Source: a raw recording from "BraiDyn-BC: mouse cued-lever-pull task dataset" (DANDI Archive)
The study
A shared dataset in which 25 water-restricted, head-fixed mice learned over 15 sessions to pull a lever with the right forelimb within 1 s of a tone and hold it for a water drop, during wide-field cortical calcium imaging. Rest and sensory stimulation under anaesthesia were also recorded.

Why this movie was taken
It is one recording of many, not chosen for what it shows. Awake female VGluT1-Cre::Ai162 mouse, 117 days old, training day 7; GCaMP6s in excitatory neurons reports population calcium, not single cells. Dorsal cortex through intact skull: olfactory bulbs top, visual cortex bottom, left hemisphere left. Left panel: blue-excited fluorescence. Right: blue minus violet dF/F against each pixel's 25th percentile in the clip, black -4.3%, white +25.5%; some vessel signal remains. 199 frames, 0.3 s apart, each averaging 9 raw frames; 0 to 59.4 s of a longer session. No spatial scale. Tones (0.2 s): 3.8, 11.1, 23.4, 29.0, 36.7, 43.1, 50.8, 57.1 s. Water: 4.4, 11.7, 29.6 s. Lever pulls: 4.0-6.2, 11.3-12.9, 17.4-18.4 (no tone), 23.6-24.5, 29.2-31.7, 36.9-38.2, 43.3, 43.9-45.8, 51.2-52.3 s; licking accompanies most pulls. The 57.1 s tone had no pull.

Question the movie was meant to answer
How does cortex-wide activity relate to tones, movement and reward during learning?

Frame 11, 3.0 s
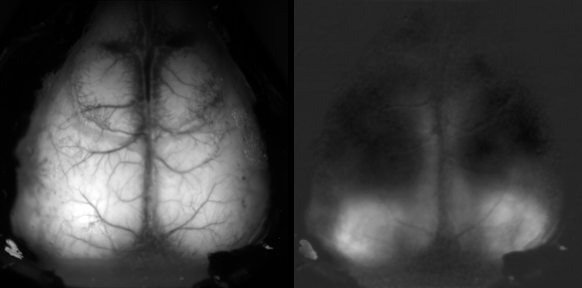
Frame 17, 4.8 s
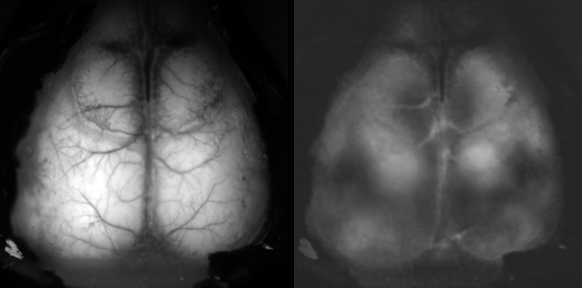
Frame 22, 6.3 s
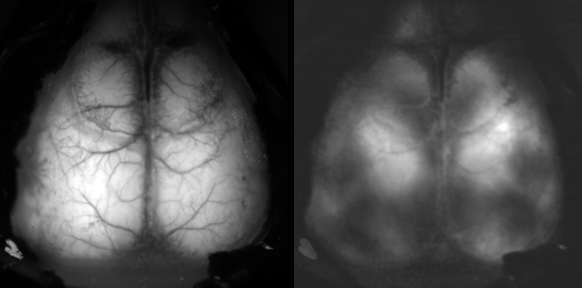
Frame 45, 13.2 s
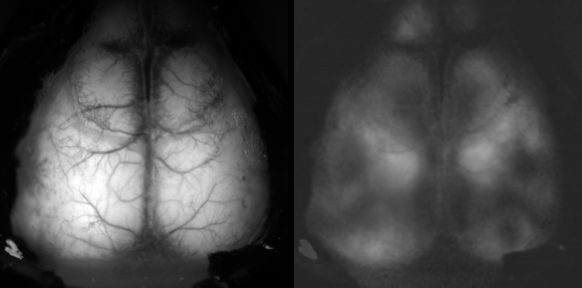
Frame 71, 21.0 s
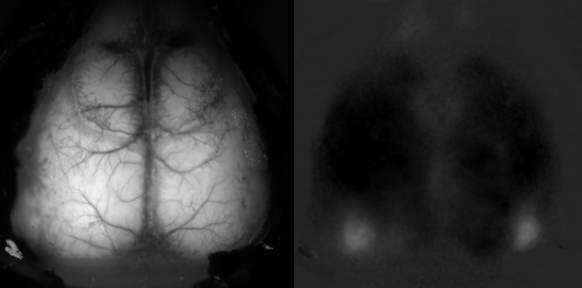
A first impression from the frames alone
Abrupt bilateral visual bursts recur between pulls, several of them about 2-3 s after lever return. Seen: visual cortex brightens on both sides within about one frame at 2.7, 8.4, 15.0, 19.2, 21.3, 28.2, 55.2 and 56.7 s, mostly without a tone, water or body load. Against the lever log, 8.4, 15.0, 21.3 and 55.2 s fall about 2.1-2.9 s after a lever return and 28.2 s falls 3.7 s after. No comparable burst follows the 31.7 or 45.8 s returns. Known: saccades, light input and arousal events can all drive mouse visual cortex. Inference: the bursts may be released when the movement state ends, for example by gaze or pupil resetting, rather than being scattered at random. The same mouse shows similar bursts at rest, so movement offset could at most bias their timing.

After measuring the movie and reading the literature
Visual cortex bursts, not shown timed to lever release
In one mouse working in the dark, both visual cortices repeatedly lit up together for about a second or less, the larger flashes mostly between lever pulls, but in these one-minute clips their timing was not shown to be set by the lever's return, and neither stillness nor eye movement was shown to cause them.

Three limits come first. Eye movements and pupil could not be tested, the session beyond one minute was not available, and the test of the proposed 2.1-2.9 s lever-return timing came out against it.

What is seen is real. All 8 events the first reader listed are bilateral brightenings of visual cortex, up to 19% dF/F in a single 0.3 s frame; four of them take two or three frames. They are already in raw blue fluorescence, and the inferred violet signal hardly changes. Averaging nine raw frames and a fixed per-pixel baseline could not create such steps, but averaging hides their onset order and the one-minute excerpt limits the counts. The reader missed smaller or asymmetric events at 16.5, 39.0 and 43.2 s. The task ran in darkness with excitation light shielded.

Lever return is not shown to time them. Here 3 of 10 onsets fall 2.1-2.9 s after a return (1.6 expected, p=0.19); on day 13 of the same mouse, 1 of 12 (1.8 expected); no movie's mean activity 1.8-3.0 s after return is significantly raised. Evidence on the other side is a pooled excess at 1.8-3.1 s (8-10 of 16-23 onsets, p=0.015-0.03) and a day-13 peak near 3 s that exceeds the pointwise shifted band. That window was chosen after viewing, and fails a window search and a low-load restriction. About 17 returns cannot rule out a weak effect.

Large bursts in this mouse favour the gaps between pulls: with a detector using visual cortex alone, 18 of 19 onsets above 7% in two task movies lie outside pulls, but only 23 of 29 at 5%, pulls taking about a quarter of the time. Onsets also favour low body load (17 of 22 versus 10.6, p=0.003). Yet among non-pull frames the preference is weak (16 of 21 versus 13.0, p=0.12; p=0.04-0.16 across detectors), is not significant at rest (3 of 15 versus 2.0), and is absent in three other mice. Stillness as a separate gate is therefore not established. Gap timing explains the apparent latency by inference.

Bursts also occur at rest in the same mouse, often more than 5 s from any pull. In three other mice, 6 of 9 large steps fall within pulls. Saccades are a possible trigger, since mouse V1 responds to them without retinal input, though at a published 3 per minute against 10-16 bursts here. The dataset paper's text does not report these bursts. The nearest paper opened describes bilateral ongoing activity in awake mouse cortex. What remains is a further example in one animal, with cause untested.

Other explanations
1. Release at a set delay after movement. For: pooled 1.8-3.1 s window, chosen after viewing, 8-10 of 16-23 versus 3.8-5.4, p=0.015-0.03 uncorrected; day-13 cluster at 2.9-3.1 s and pointwise excess near 3.3 s. Against: not significant after searching window position (p=0.15; 0.19-0.53) or within low-load time (p=0.15); proposed 2.1-2.9 s window pooled 4 of 22, 3.3 expected; no burst after two returns; frequent bursts at rest over 5 s from any pull. About 17 returns, so low power. 0.15.
2. Saccades, blinks or pupil changes as immediate trigger (compatible with the main reading). For: V1 saccade responses persist in TTX-blinded mice. Against, weakly: 3.1 saccades per minute there versus 10-16 bursts per minute here. Untested. 0.3 for most bursts.
3. External light. The task was in darkness with excitation shielded; events are irregular and occur at rest. Steady infrared LEDs only. Light leak not measured. 0.05.
4. Blood-flow or motion artefact. Raw-blue steps, small inferred violet change, similar posterior maps (mean pairwise correlation 0.80 and 0.83, minimum 0.48). 0.03.
5. Epileptiform events. No LFP; not excluded. 0.05.

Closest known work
Nearest opened: PMC6510533 (passages), ongoing widefield activity in awake mouse cortex that is largely bilateral, in visual as well as other areas. Same: bilateral ongoing visual activity. Differs: task with a screen, no separation of abrupt visual bursts by pull state in the passages read. What is left as new is only the description of such bursts between pulls in one mouse. Others opened in passages: PMC9534749, V1 saccade responses without retinal input; possible trigger, unit recordings. PMC10506534, saccade-responsive neurons, two-photon, gray screen rather than darkness. PMC5883328, arousal and running effects on visual cortical voltage, not discrete bursts. PMC9671502, widefield before self-initiated pulls, not after. Abstract only: PMC5550430, drug-induced V1 interictal events.

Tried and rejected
Latency nulls by random placement and circular shift for 2.1-2.9, 1.8-3.1 and 1.7-3.5 s; best-window search; thresholds 4-10%; return-triggered averages in six movies (none significantly above shift over 1.8-3.0 s; mouse 119 rest 5.1 versus 4.9, p=0.48); low-load restriction. My first detector required visual to rise above anterior cortex, which could hide bursts during movement; rerun without it, which raised other-mouse counts from 2-4 to 7-9 at 5%, so the earlier "rare in other mice" claim is narrowed to isolated, large events outside pulls (3 in three movies above 10%). Difference maps in a check span two frames and misrepresent the 8.4 s event. Rest-movie count is 15-17 depending on the detector. Eye video, separate violet, fine body load and the full session were not reachable.

